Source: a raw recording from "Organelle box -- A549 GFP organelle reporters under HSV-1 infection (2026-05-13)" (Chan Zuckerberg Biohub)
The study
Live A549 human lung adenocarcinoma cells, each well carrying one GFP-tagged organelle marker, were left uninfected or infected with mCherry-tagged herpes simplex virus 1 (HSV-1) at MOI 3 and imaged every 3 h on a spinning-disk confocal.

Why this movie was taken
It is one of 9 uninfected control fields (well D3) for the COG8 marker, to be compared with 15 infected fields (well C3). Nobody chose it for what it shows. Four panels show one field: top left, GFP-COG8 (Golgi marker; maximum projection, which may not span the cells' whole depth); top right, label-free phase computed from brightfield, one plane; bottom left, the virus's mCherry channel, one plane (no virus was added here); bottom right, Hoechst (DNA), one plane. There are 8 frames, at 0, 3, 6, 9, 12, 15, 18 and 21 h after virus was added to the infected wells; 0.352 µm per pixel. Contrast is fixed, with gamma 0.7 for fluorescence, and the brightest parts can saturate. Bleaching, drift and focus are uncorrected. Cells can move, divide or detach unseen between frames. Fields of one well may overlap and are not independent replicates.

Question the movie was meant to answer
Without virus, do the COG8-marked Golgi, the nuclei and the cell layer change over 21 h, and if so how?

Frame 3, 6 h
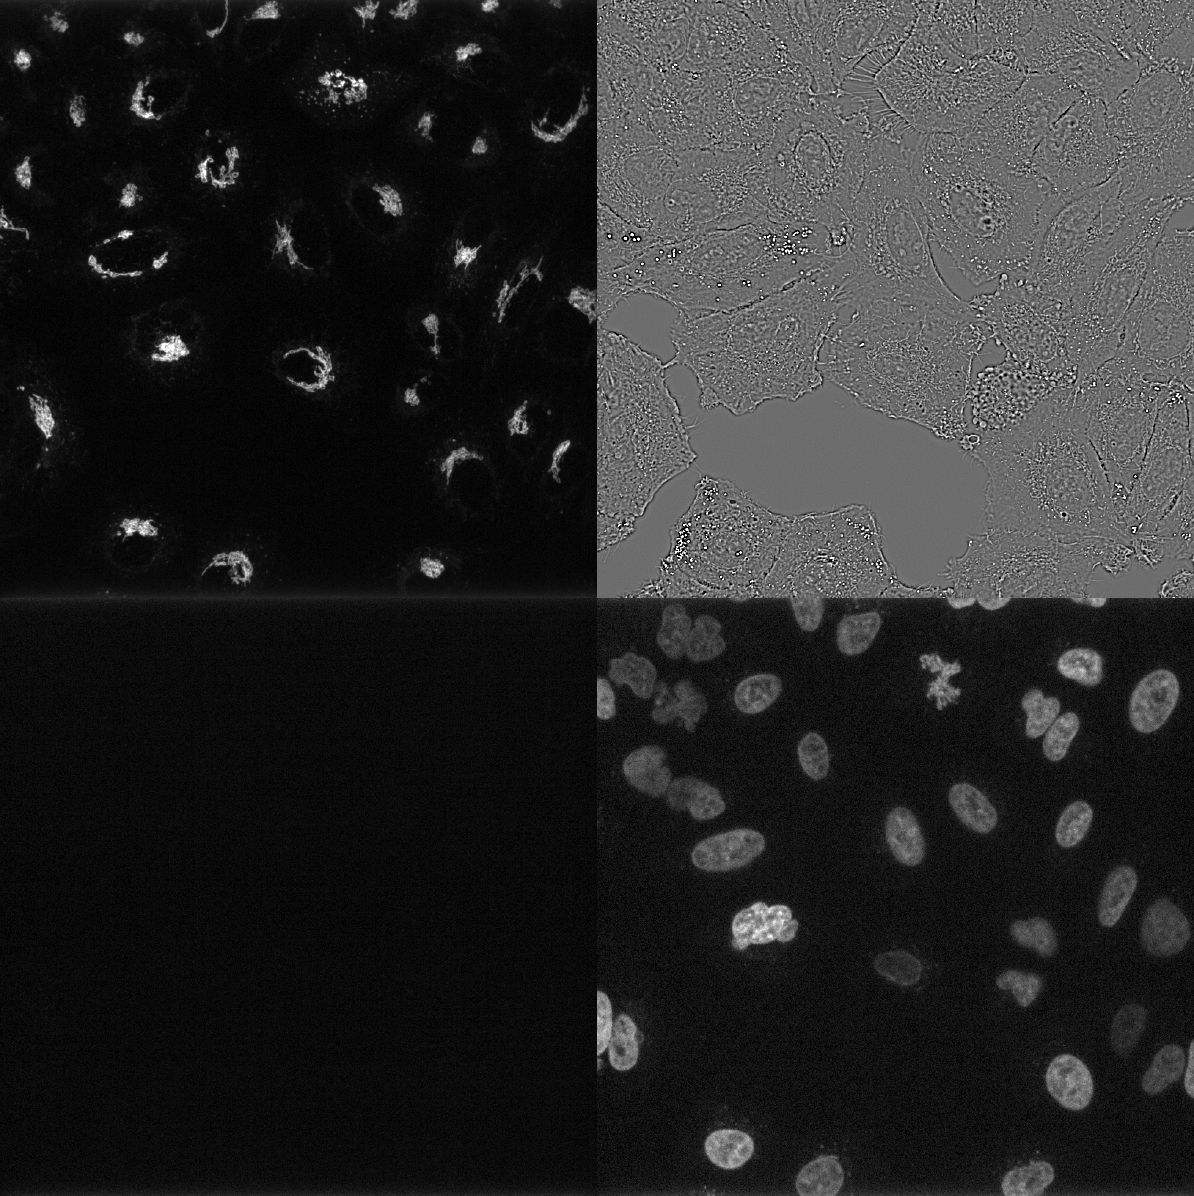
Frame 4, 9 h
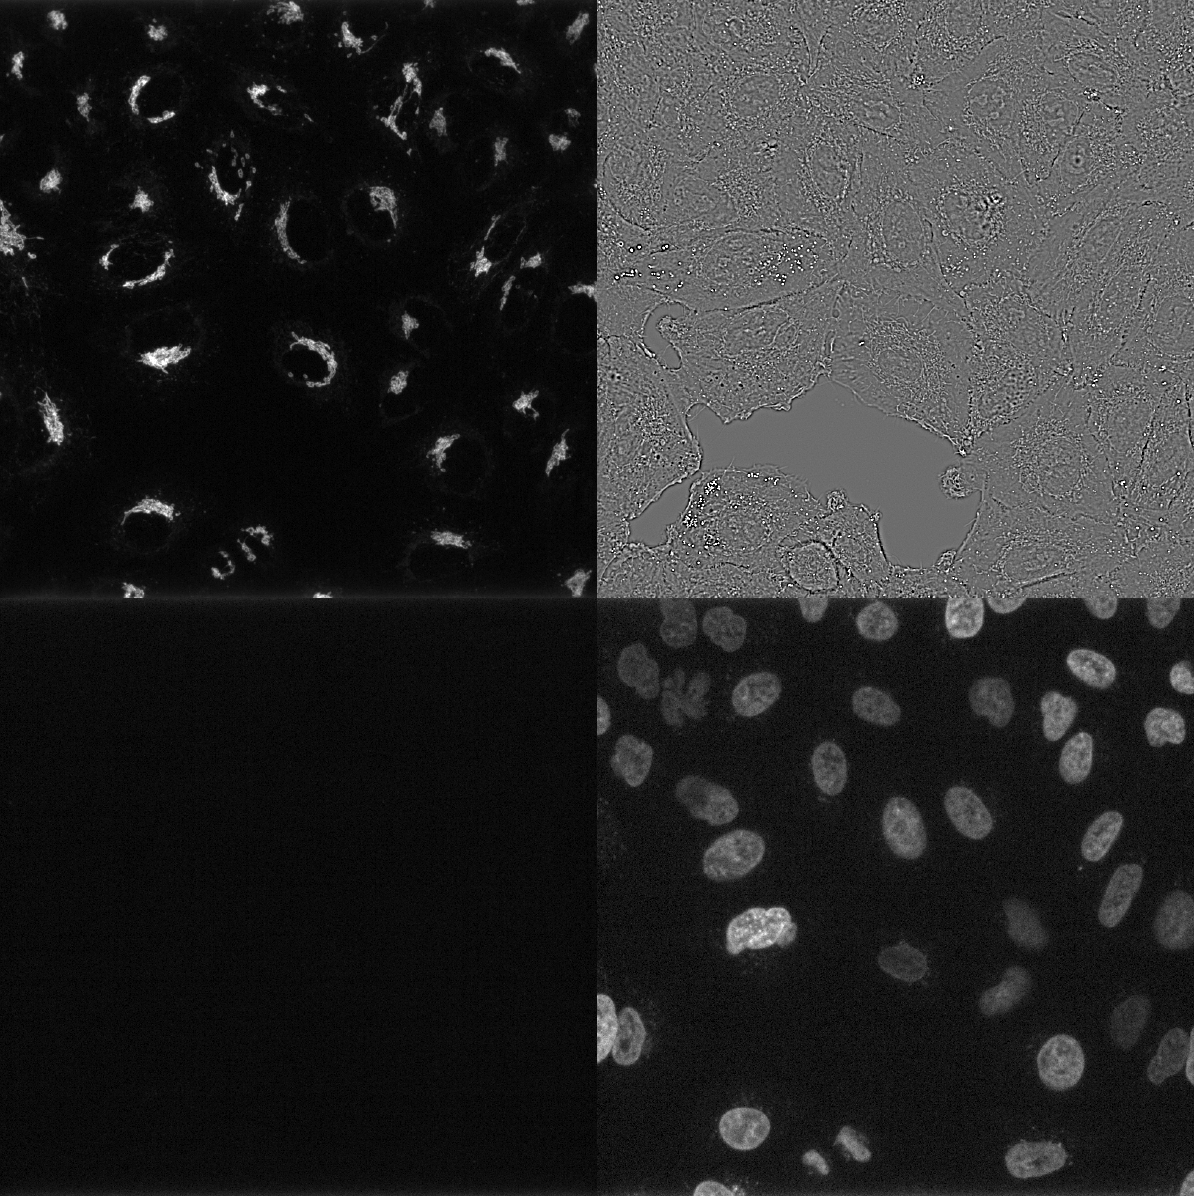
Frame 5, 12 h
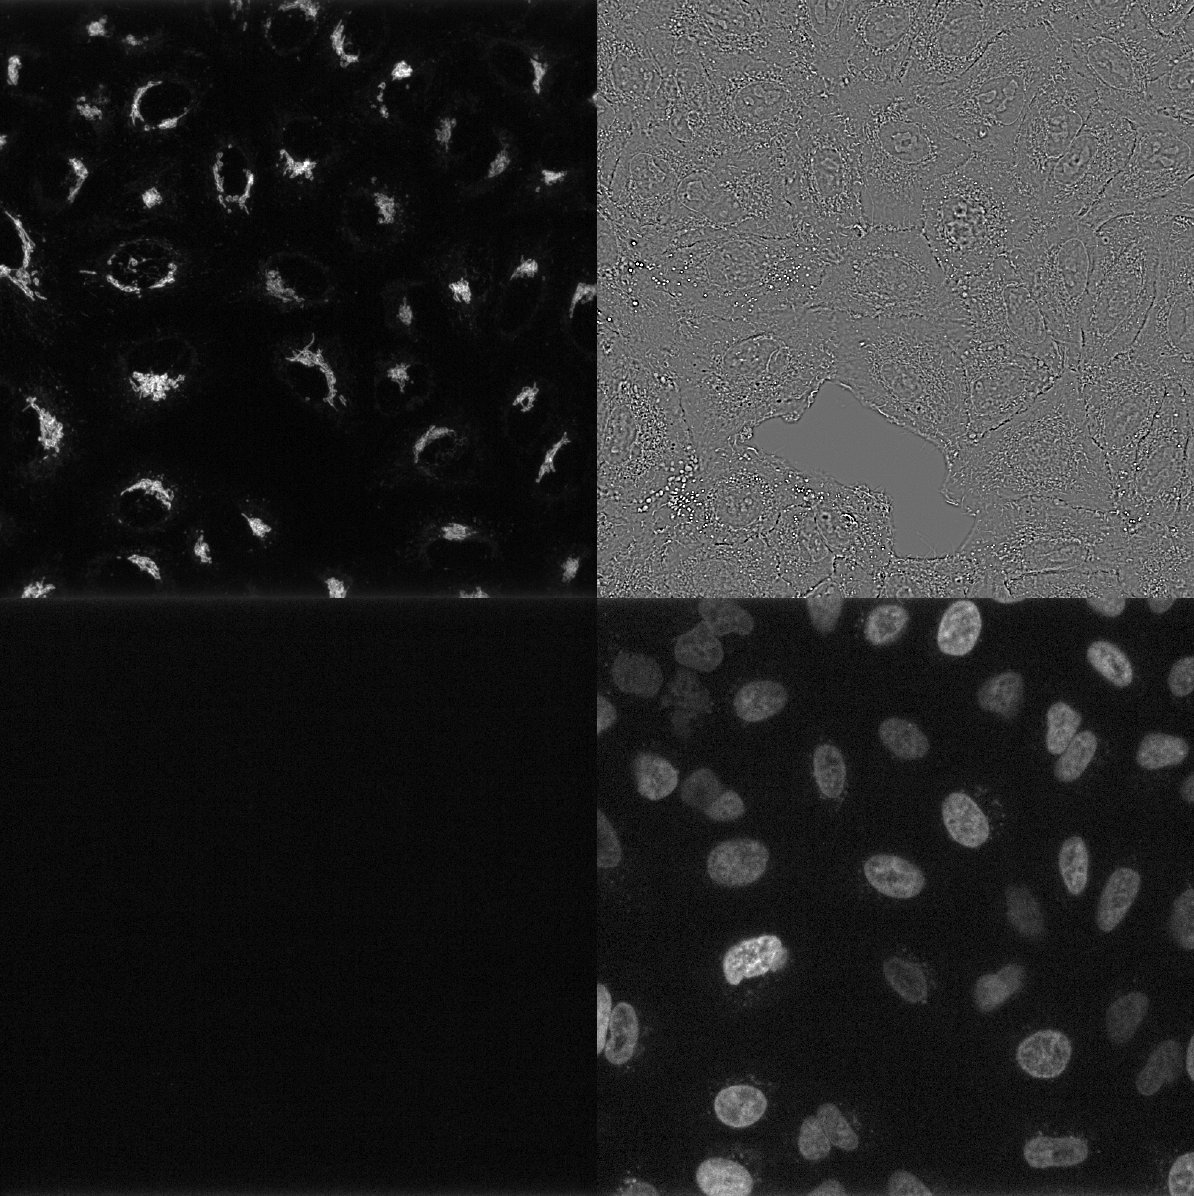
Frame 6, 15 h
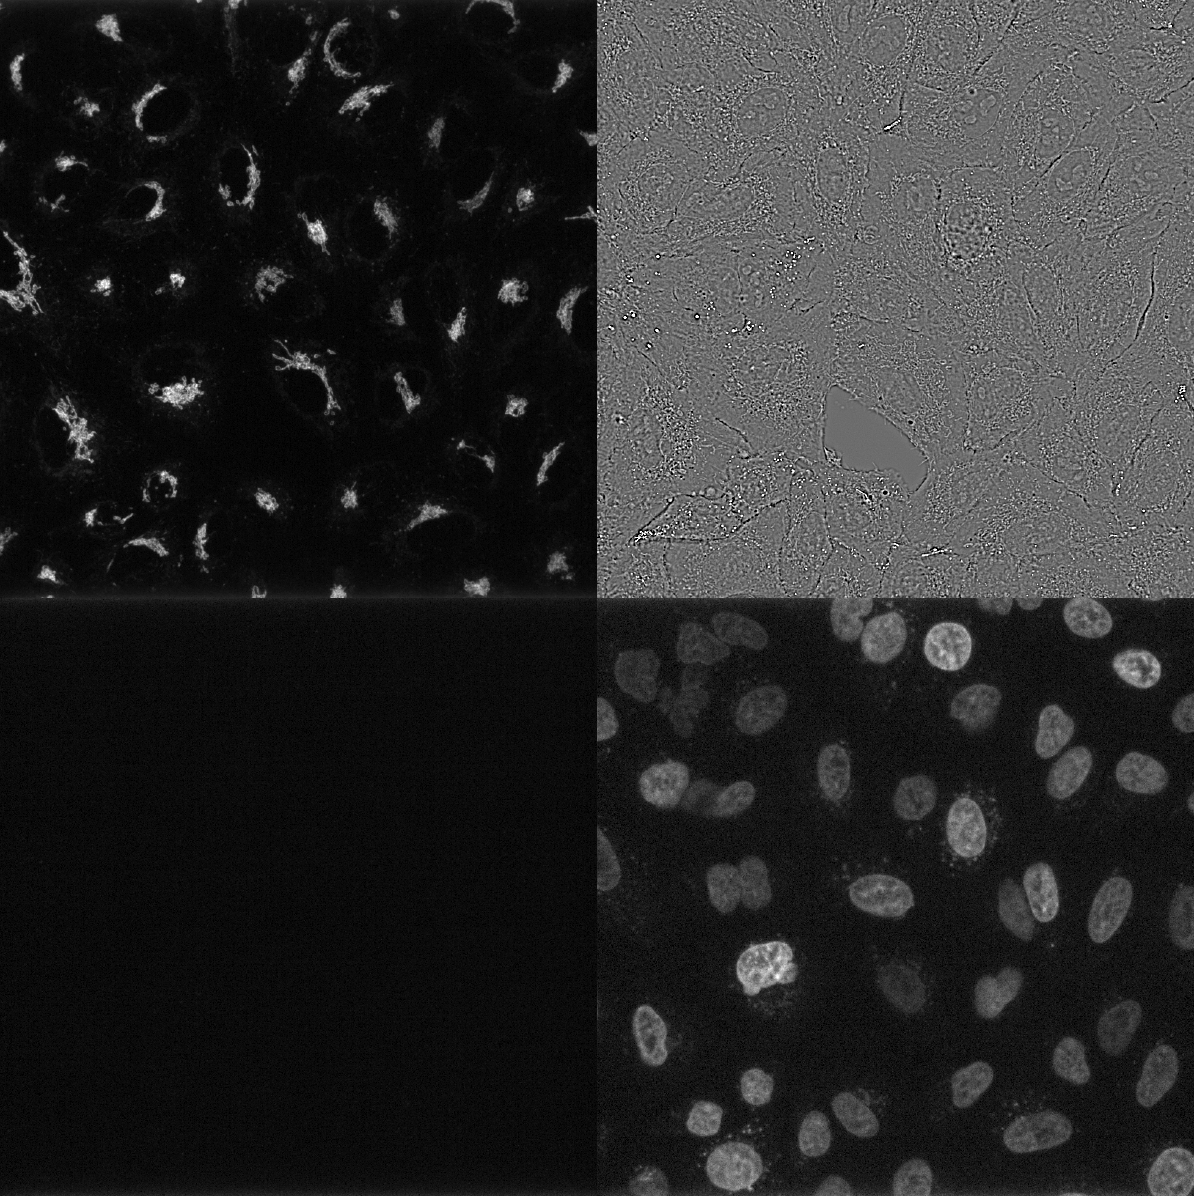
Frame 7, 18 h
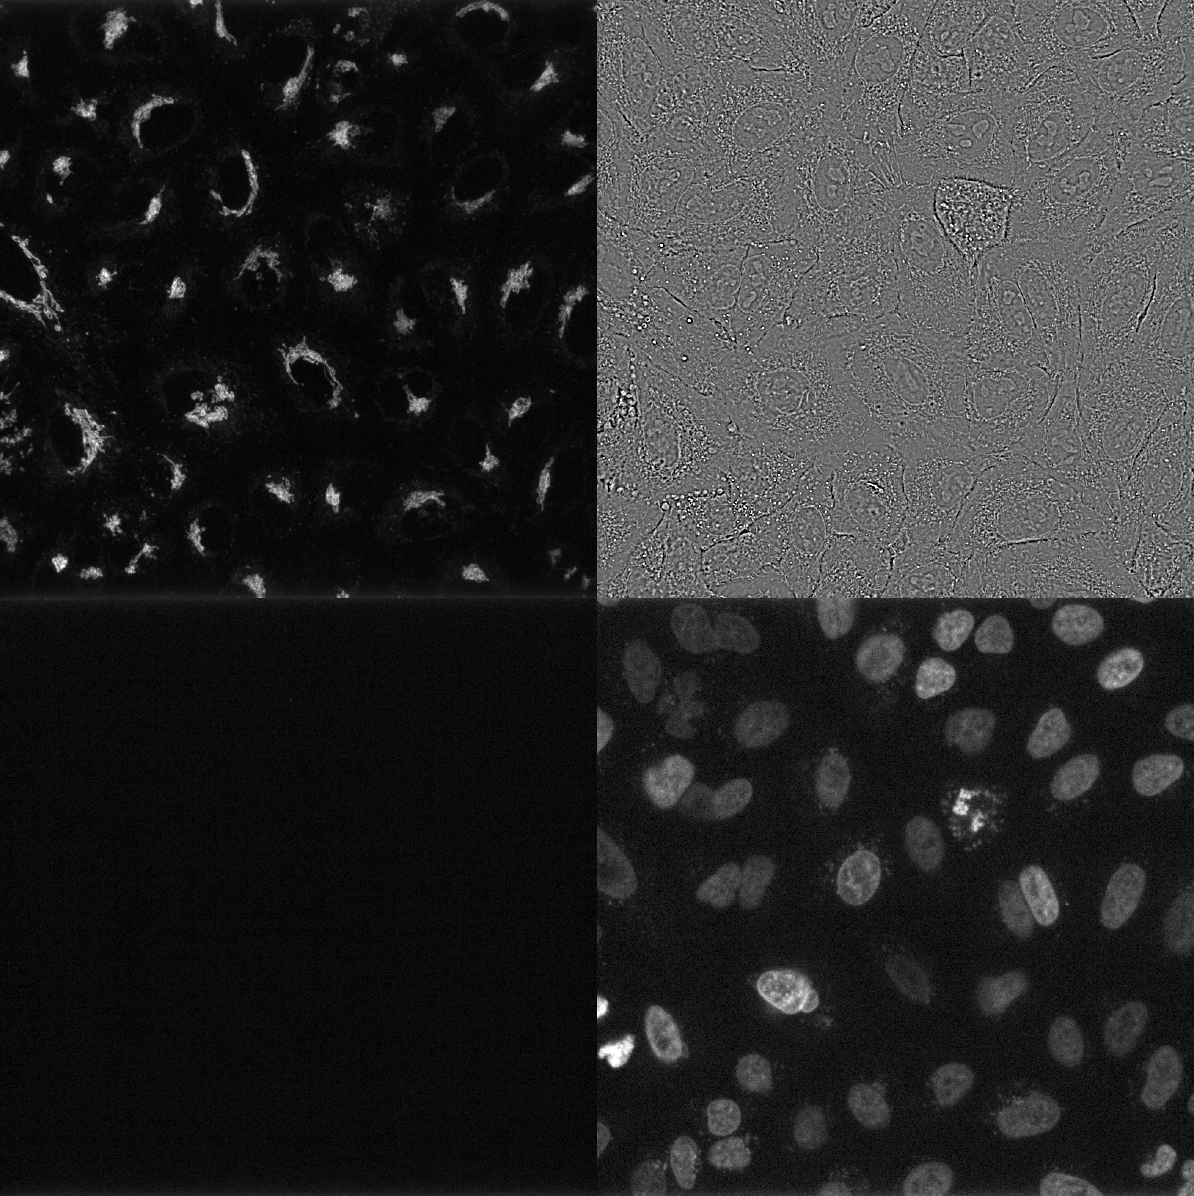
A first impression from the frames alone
Hoechst-positive cytoplasmic puncta accumulate, unevenly between cells, without virus. The frames show specks outside the nuclei becoming more evident, from about 1 detected per nucleus at 6 h to about 3 at 15 and 21 h (earlier measurement). Nuclei are about equally sharp at 6 and 21 h, so focus probably does not explain the whole rise. Some cells carry halos of specks while neighbours have almost none, which argues against simple background. Candidates are dye trapped in lysosomes, mitochondrial nucleoids, cytosolic DNA or mycoplasma; the movie cannot separate them. This matters for the HSV-1 comparison, since cytoplasmic DNA spots in infected wells could otherwise be credited to virus. Some specks are already visible near upper nuclei at 3 h, so they do not arise from nothing at 12 h.

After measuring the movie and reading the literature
Blue dye specks gather around uninfected cells' nuclei
In one well of cells that never received virus, all four fields examined showed more small specks of blue DNA dye near the nuclei at 21 hours than at the start, so seeing such specks in an infected cell does not by itself point to virus.

Some needed tests could not be run. There is no Hoechst z-stack, unstained control, lysosome marker or second well, so the identity of the specks and the cause of their increase are untested.

What is seen: uninfected A549 cells carry small Hoechst-channel specks in the cytoplasm, more at 21 h than at 0 h in 4 of 4 control fields of one well. In the main movie the count per nucleus is 0.2 at 0 h, about 1 from 3 to 12 h, 2 at 15 h, 1.5 at 18 h and 3.5 at 21 h. At 21 h a third of nuclei have five or more and a fifth have none. These are not noise: at 21 h bright spots outnumber inverted ones about 20 to 1, and cell-free area held one spot in 240,970 pixels, though most of that area is from early frames.

Focus shapes the curve. The 0 h and 18 h frames are soft, and a one-pixel blur of the 21 h frame removes over half the specks. At matched nuclear sharpness late frames still hold two to six times more in 4 of 4 fields, significantly in 3 of 4. Because Hoechst is one plane, a change in the depth of cytoplasm sampled remains possible.

Specks occur in 2 of 2 infected fields too, so their presence is not a sign of virus. Their number may not be independent of infection: it is above controls at 9-12 h and below at 15-21 h. Infected nuclei change so much that I do not read this as a viral effect.

Specks often cap one side of the nucleus near the Golgi, in granular cytoplasm, though one field also has late specks far from nuclei. The one cell followed was vacuolated at 0 h; it gains a cap at 12 h and a halo at 15 h, has condensed chromatin at 18 h, and is replaced by two speckled nuclei at 21 h, probably a division. Lysosomal dye is the best reading, about 50%: Hoechst is a weak base, but the paper showing this also finds its protonated forms dim at membranes (PMC7674423). Nuclear dye falls in the pooled controls but little in the main movie, and background rises in three of four fields, so general brightening is weakened rather than closed. Nucleoids, other DNA, mycoplasma and blue autofluorescence stay open.

The record reports none of this. The nearest paper opened, PMC12270630, already describes non-mycoplasma Hoechst spots in cytoplasm; only the A549 time course is added. The archive's LAMP1 line would be a direct test.

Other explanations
1. Focus or changing cell depth is the main cause (about 25%). FOR: the 15 h up, 18 h down, 21 h up pattern is shared by 3 of 4 fields (not D_3_7) and follows sharpness; slight blur removes most specks; crowding may bring more cytoplasm into the plane. Nuclear sharpness is not proof of equal cytoplasmic depth. AGAINST: rise in all sharpness quartiles and in matched nuclei; 15 h exceeds the sharper 6 h. Can be combined with any identity below.
2. Mitochondrial nucleoids (about 15%). FOR: DNA dyes show them in live cells (PMC6143240). AGAINST: about 490-980 per HeLa cell (PMC5595809), expected in every cell; 20% of nuclei here have no counted speck. Detecting only the brightest remains possible; the far-from-nucleus specks fit.
3. Cytosolic DNA, or DNA in lysosomes from debris (about 10%). FOR: host DNA spots in cytoplasm reported (PMC12270630). AGAINST: many small even specks in intact cells. Not excluded.
4. Mycoplasma (about 4%). AGAINST: rings the membrane, whereas these cap nuclei. FOR: size, increase with time. Not excluded without PCR.
5. Blue autofluorescence (about 8%). Untested without unstained cells. A red excess at specks is statistically clear in controls (0.78, s.e. 0.08; 1.64 in the brightest tenth) but about 3% of blue amplitude and uncorrelated with it (rho 0.05).
6. GFP bleed-through (<2%). Mean GFP is higher at specks (diff 37) because they lie near Golgi; local GFP peaks do not follow blue amplitude (rho 0.07).
7. Camera noise or display alone (<1%).
Figures overlap and need not sum to 100%.

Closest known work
NEAREST: PMC12270630 (passages opened). Same: Hoechst-positive cytoplasmic spots in mammalian cells that are not mycoplasma and can mimic it. Differs: B16 and MDA-MB-231 cells treated for mycoplasma, spots attributed to host DNA, no time course. Left as new: only a per-nucleus count over 21 h in A549, one well, as a background for infection imaging.
PMC7674423 (passages opened): Hoechst 33342 as a pH-sensitive base; bacteria and liposomes, no lysosomal puncta.
PMC1977212 (passages opened): Hoechst redistributes over hours, between cells of spheroids, not organelles.
PMC11468280, PMC3599614, PMC10906819, passages opened: long live Hoechst imaging; the passages returned mention no puncta (full texts not read).
PMC6143240, PMC5595809, passages opened: nucleoids shown by DNA dyes in live cells, mainly SYBR dyes.
PMC4359223 (opening only): carcinoma lysosomes sequester weak bases; other compound.
I found no paper plotting this, but ten searches of open papers cannot show that none exists.

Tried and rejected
Could the processing make it? Projection: no for specks (Hoechst is one plane), but single-plane sampling could produce part of the rise, untested. Gamma, size reduction and fixed contrast: contrast is constant and gamma was undone; they cannot create a late-only rise, though resizing sets the smallest speck seen. Averaging: none in time; frames are single 3 h samples, so speck identity cannot be followed.
Rejected: noise alone; GFP bleed-through. Weakened, not closed: focus alone; global brightening.
Other nulls: no consistent link of density with the nucleus's own brightness (rho -0.03 to 0.16); a link with nuclear area (rho 0.04-0.33) is unexplained. Mean phase value at specks hardly differs (lower at 47%).
Checks stopped on a formatting error and were completed; a check's printout was cut before the infected fields, supplied by checks.

